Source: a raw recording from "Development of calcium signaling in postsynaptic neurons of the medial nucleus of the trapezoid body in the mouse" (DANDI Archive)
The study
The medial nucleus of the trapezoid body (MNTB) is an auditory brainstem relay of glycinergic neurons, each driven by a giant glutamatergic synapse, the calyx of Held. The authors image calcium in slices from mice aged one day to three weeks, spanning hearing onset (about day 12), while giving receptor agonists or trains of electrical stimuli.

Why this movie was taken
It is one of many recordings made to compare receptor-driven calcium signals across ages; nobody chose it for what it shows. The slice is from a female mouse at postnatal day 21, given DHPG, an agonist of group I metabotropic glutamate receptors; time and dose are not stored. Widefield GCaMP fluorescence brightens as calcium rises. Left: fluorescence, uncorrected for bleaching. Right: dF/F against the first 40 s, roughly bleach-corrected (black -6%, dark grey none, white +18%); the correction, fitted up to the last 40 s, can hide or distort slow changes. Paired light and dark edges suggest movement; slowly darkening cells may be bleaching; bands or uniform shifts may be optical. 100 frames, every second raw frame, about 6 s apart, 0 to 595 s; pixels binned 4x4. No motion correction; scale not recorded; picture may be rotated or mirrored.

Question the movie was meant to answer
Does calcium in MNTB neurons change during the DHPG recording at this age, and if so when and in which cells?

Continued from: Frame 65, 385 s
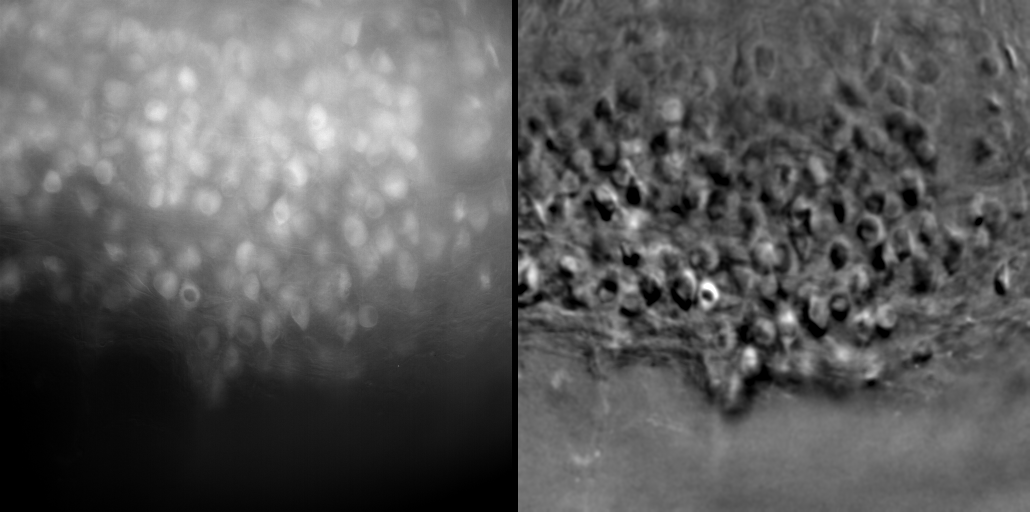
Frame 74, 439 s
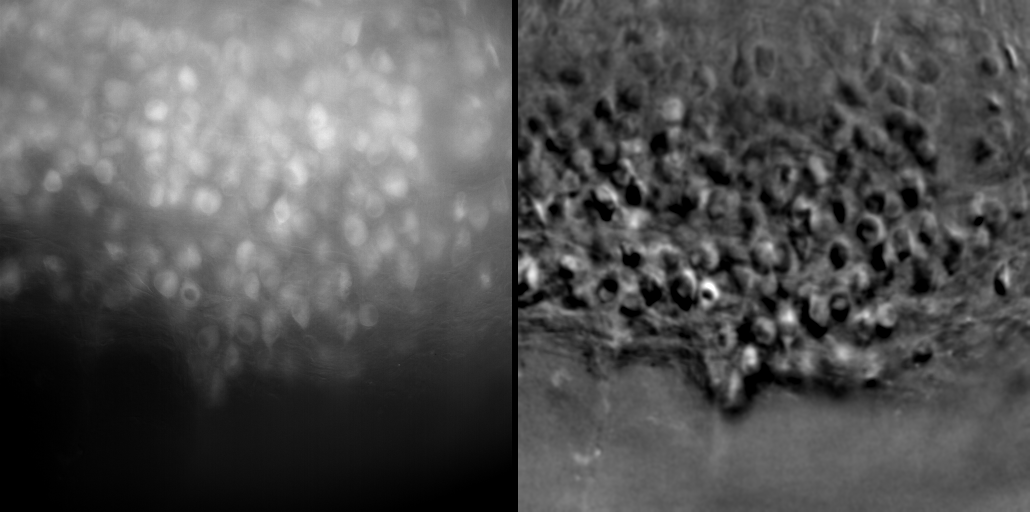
Two more neurons in the densely labelled MNTB raise their calcium while the round neuron near the sparse border recovers. One soma completes the climb it began at about 379 s, peaks at 391 to 397 s and then declines. A second, which had been dimming, turns upward at about 427 s and is nearly at its peak by 439 s, filling its whole cell body while the slice is almost still. The two events are over 30 s apart, so the cells are not answering one common step of drive.

The round neuron loses about a third of its rise within half a minute of the 367 s peak and then creeps down. Its broad ring remains nearly closed through about 403 s, thins from 409 s, and by 439 s the side facing the elongated soma has largely gone dark. The early fall fits pumps clearing cytoplasmic calcium; the later lopsided loss suggests that a local shift or shape change contributes, since calcium should fall fairly evenly around a small soma. The soma that peaked at 313 s holds a residual elevation of about a third of its rise, which slow recovery or altered focus could produce. The slight field-wide darkening at 439 s is optical. No mGluR-driven population response has appeared.

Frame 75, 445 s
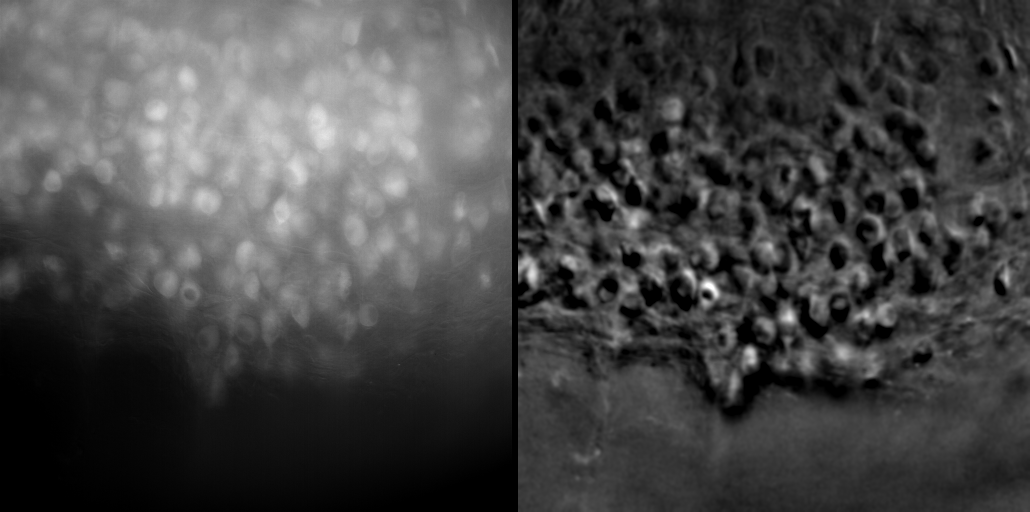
One MNTB neuron in the dense labelling reaches the peak of its calcium rise at 445 s, while the population shows no shared change from 439 s. That soma has climbed since about 427 s to roughly 7% above its earlier fluorescence, and it gains slightly on its surroundings even as the whole field darkens. The darkening is nearly uniform across densely labelled tissue, border fibres and the region without labelled cells, and most somata keep almost the same contrast. Calcium clearance would lower the neurons relative to unlabelled tissue, so this is another drop in illumination or background light, larger than the one at 439 s.

The other recently active cells hold their states beneath it. The round neuron keeps its lopsided ring, the soma that peaked at 313 s keeps its residual elevation, and the elongated soma keeps its bright interior and dark flank, with no sign of new slice movement. A rise lasting nearly 20 s is longer than a single spike would be expected to drive and suggests a train of spikes or store release, but adjacent somata do not share it, leaving any mGluR-driven response cell by cell and unproven.

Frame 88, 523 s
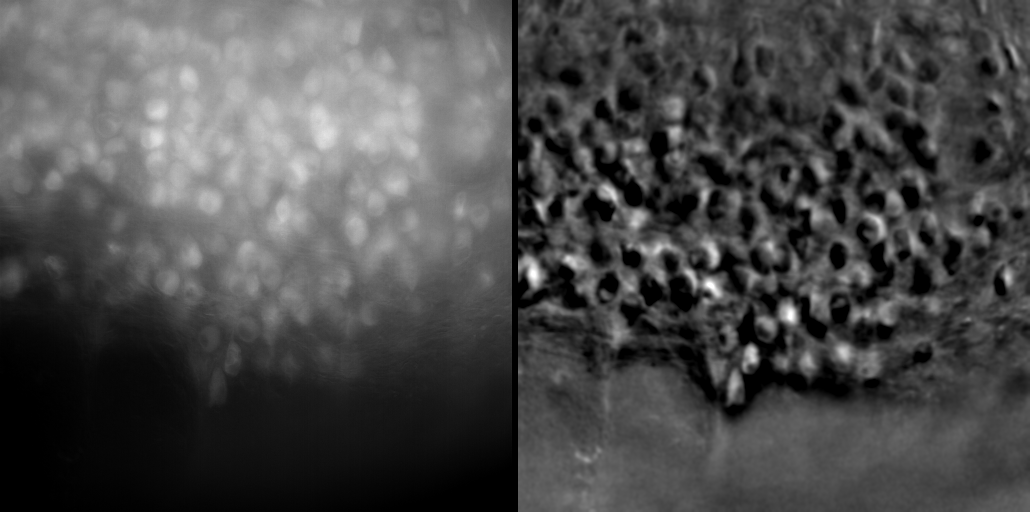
Calcium rises one after another in at least six MNTB neurons between 481 and 523 s, the densest run of events so far. Three somata in the densely labelled part begin at about 481 to 487 s and peak at 499 to 505 s, and two adjacent ones follow, peaking at 511 and 523 s. Each gains roughly 7 to 10%, fills its soma and rises over 12 to 20 s; those with time to do so start to decline. A small soma near the border climbs over the same period into a compact patch by 511 to 523 s, and a weaker event elsewhere peaked at 469 s.

The onsets spread over about 30 s and most neurons stay unchanged, so this is a cluster of individual transients, not a synchronous response. Rising excitability, shared input or mGluR activation with variable delay could each raise the rate; cell damage is another possibility.

The slice also jumps at 451 s, and two somata at the protruding tip of the border sharpen, so position matters for slower changes. The round neuron's ring breaks into an uneven patch by 499 to 523 s, probably largely through this movement, and the soma that peaked at 313 s becomes less compact. The cell that peaked at 445 s loses half its rise by about 481 s, as clearance would predict.

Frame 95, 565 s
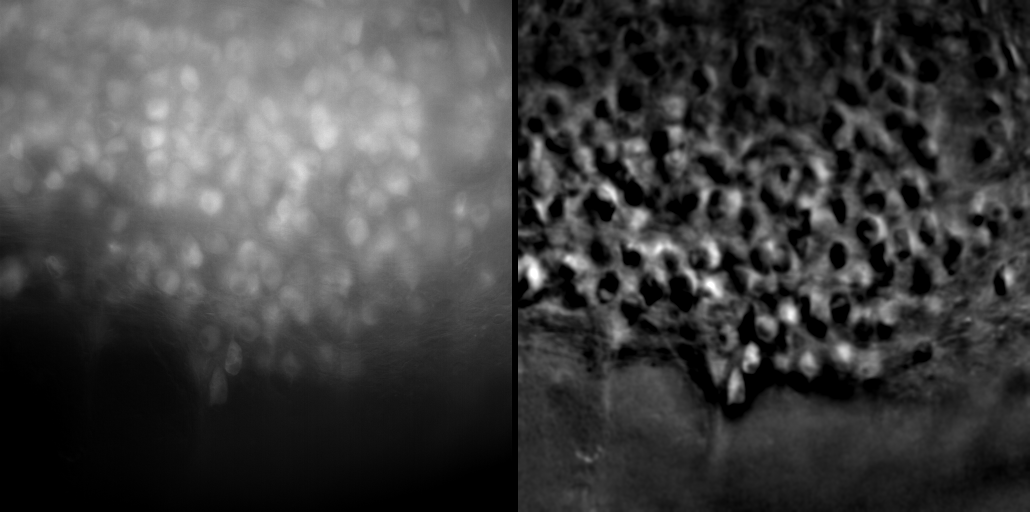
The MNTB neurons active in the previous half minute mostly recover between 523 and 565 s, and another begins to raise its calcium. The two adjacent somata that peaked at 511 and 523 s lose half their gains by 541 to 547 s, as expected when pumps clear calcium after firing or release ends. A neuron in the dense labelling gives a small, quick rise at 541 to 547 s, and another climbs steadily from about 553 s and is well above its surroundings by 565 s. One soma that peaked at 505 s starts to brighten again from about 559 s, so at least one cell can probably respond twice.

The small border soma that brightened from about 481 s dips by a few percent until 553 s and then recovers, so it is not simply resting in a new focal position, although focus may contribute. The two sharpened somata at the protruding tip hold.

At 565 s the unlabelled region and the far side of the labelled field darken together, while a broad band between them holds or gains brightness, neuropil included. Such a pattern crosses cell boundaries and appears in one step, so uneven illumination or background light explains it better than calcium entering one zone of neurons. Real events remain confined to scattered cells.

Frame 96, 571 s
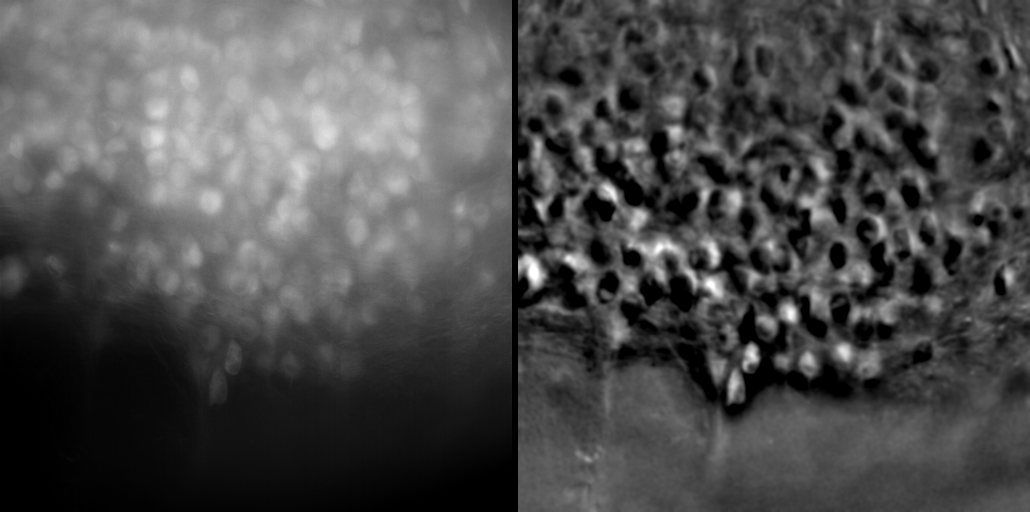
Several scattered MNTB neurons raise their calcium between 565 and 571 s, although the population as a whole does not. The soma that has climbed since about 553 s reaches its peak at 571 s, roughly 11% up. One soma deep in the labelled field, one near the elongated soma, one at the margin of the imaged field and the cell that peaked at 505 s all brighten relative to their immediate surroundings. Each had begun within the preceding 12 s, so these onsets overlap but are not locked to one instant.

The unlabelled region and the far side of the labelled field lighten again, undoing the darkening seen one frame earlier, while most somata keep the same rims, dark flanks and bright interiors. This quick reversal supports reading the 565 s pattern as uneven illumination or background light, and a change that crosses cell boundaries cannot lift single somata above their neighbours. The tip somata and border fibres keep their outlines, so movement is slight. Overlapping transients could reflect a late increase in excitability or an asynchronous mGluR effect, but no response shared by most neurons has appeared, and a slow one could be hidden by the bleach correction.

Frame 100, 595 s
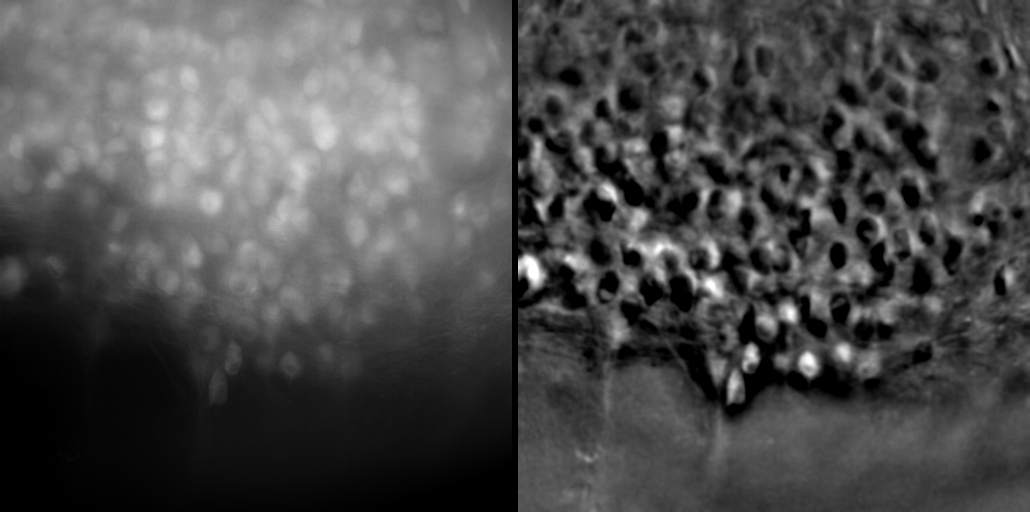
Calcium very probably rises in one border neuron of the MNTB near the end of the recording, the sharpest of several overlapping events. Its already raised soma brightens from 571 s, most steeply between 577 and 583 s, stays high at 589 s and fades by 595 s. The signal fills the cell body and appears in the uncorrected fluorescence, while adjacent bright somata, the tip cells and the border fibres hold steady. Movement or lighting should have changed these too. A rise within about 12 s and the start of a slower decline would fit a spike burst or a release from ER stores, followed by clearance; the movie cannot tell which.

Elsewhere, the soma near the elongated cell peaks at 577 s and falls, the one deep in the labelled field peaks at 583 to 589 s, a bright soma at the margin of the imaged field peaks at 589 s, and the cell that peaked at 571 s declines. Across the whole recording, then, a minority of neurons raise their calcium one at a time, more often late than early, with no response shared by the nucleus. This could be asynchronous group I mGluR signalling or spontaneous activity; unknown DHPG timing and the bleach correction prevent a choice.

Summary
MNTB neurons relay sound timing: calyx of Held input drives spikes that admit calcium, and in many neurons group I mGluRs can add calcium through Gq, IP3 and ER stores. In this P21 slice, the nucleus never showed a shared rise. Instead, roughly two dozen of about 130 resolvable somata brightened individually, most by 3 to 12% over 10 to 20 s, and many then lost half the gain in 25 to 60 s. About three did so before 216 s, about ten between 216 and 480 s, and about twelve after 480 s. Among the clearest were a pair of somata at 228 to 246 s, one soma at 301 to 313 s that had lost half its rise by about 349 s, the round border neuron at 355 to 367 s, a run of at least six somata between 481 and 523 s, and a border soma at 571 to 583 s. Meanwhile the slice kept moving, with jumps at 156, 301 and 451 s, and different somata came into focus, so many slow bright and dark patches cannot be read as calcium.

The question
The movie answers this partly. Calcium does change, in a scattered minority of MNTB neurons and at different times, with events becoming more frequent late. Abrupt rises of this size in single somata were common, whereas equally abrupt falls were absent, so drift or focus cannot account for them. Their shape, a quick climb and a slower decline, fits calcium entering or being released and then cleared. No synchronous population response appears, and the field-wide changes at 331, 349, 445 and 565 s also affect unlabelled tissue. Because DHPG timing is unknown, the events cannot be assigned to mGluRs; one other P21 DHPG recording of the series shows no such excess of abrupt rises. A weak, slow shared response could still be hidden by drift or bleach correction, so neither presence nor loss of mGluR signalling at P21 is shown.

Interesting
1. The events become more frequent, from about one per minute early to about one per 10 s at the end, although the tissue overall went out of focus. Asynchronous mGluR-driven release as the drug takes effect could do this; so could rising excitability or slow damage. I am confident of the increase and unsure of its cause. Logged DHPG timing, a vehicle recording, and mGluR1/5 blockers with a viability dye would separate these.

2. Most cells took 10 to 20 s to rise, but one soma flashed at 307 s alone and was back by 313 s. The slow events could be spike trains or store release, the brief one a short burst. I am fairly sure of the difference, with one clear brief example. Faster imaging with simultaneous recording, then tetrodotoxin or store depletion, would test it.

3. The tissue changed position or focus unevenly: border somata and fibres changed most, and two tip cells came into view. Swelling or relaxation of the slice is a guess; flow or stage drift could contribute. I am confident of the movement only. Repeated z-stacks with a calcium-insensitive marker, with and without DHPG, would test it.

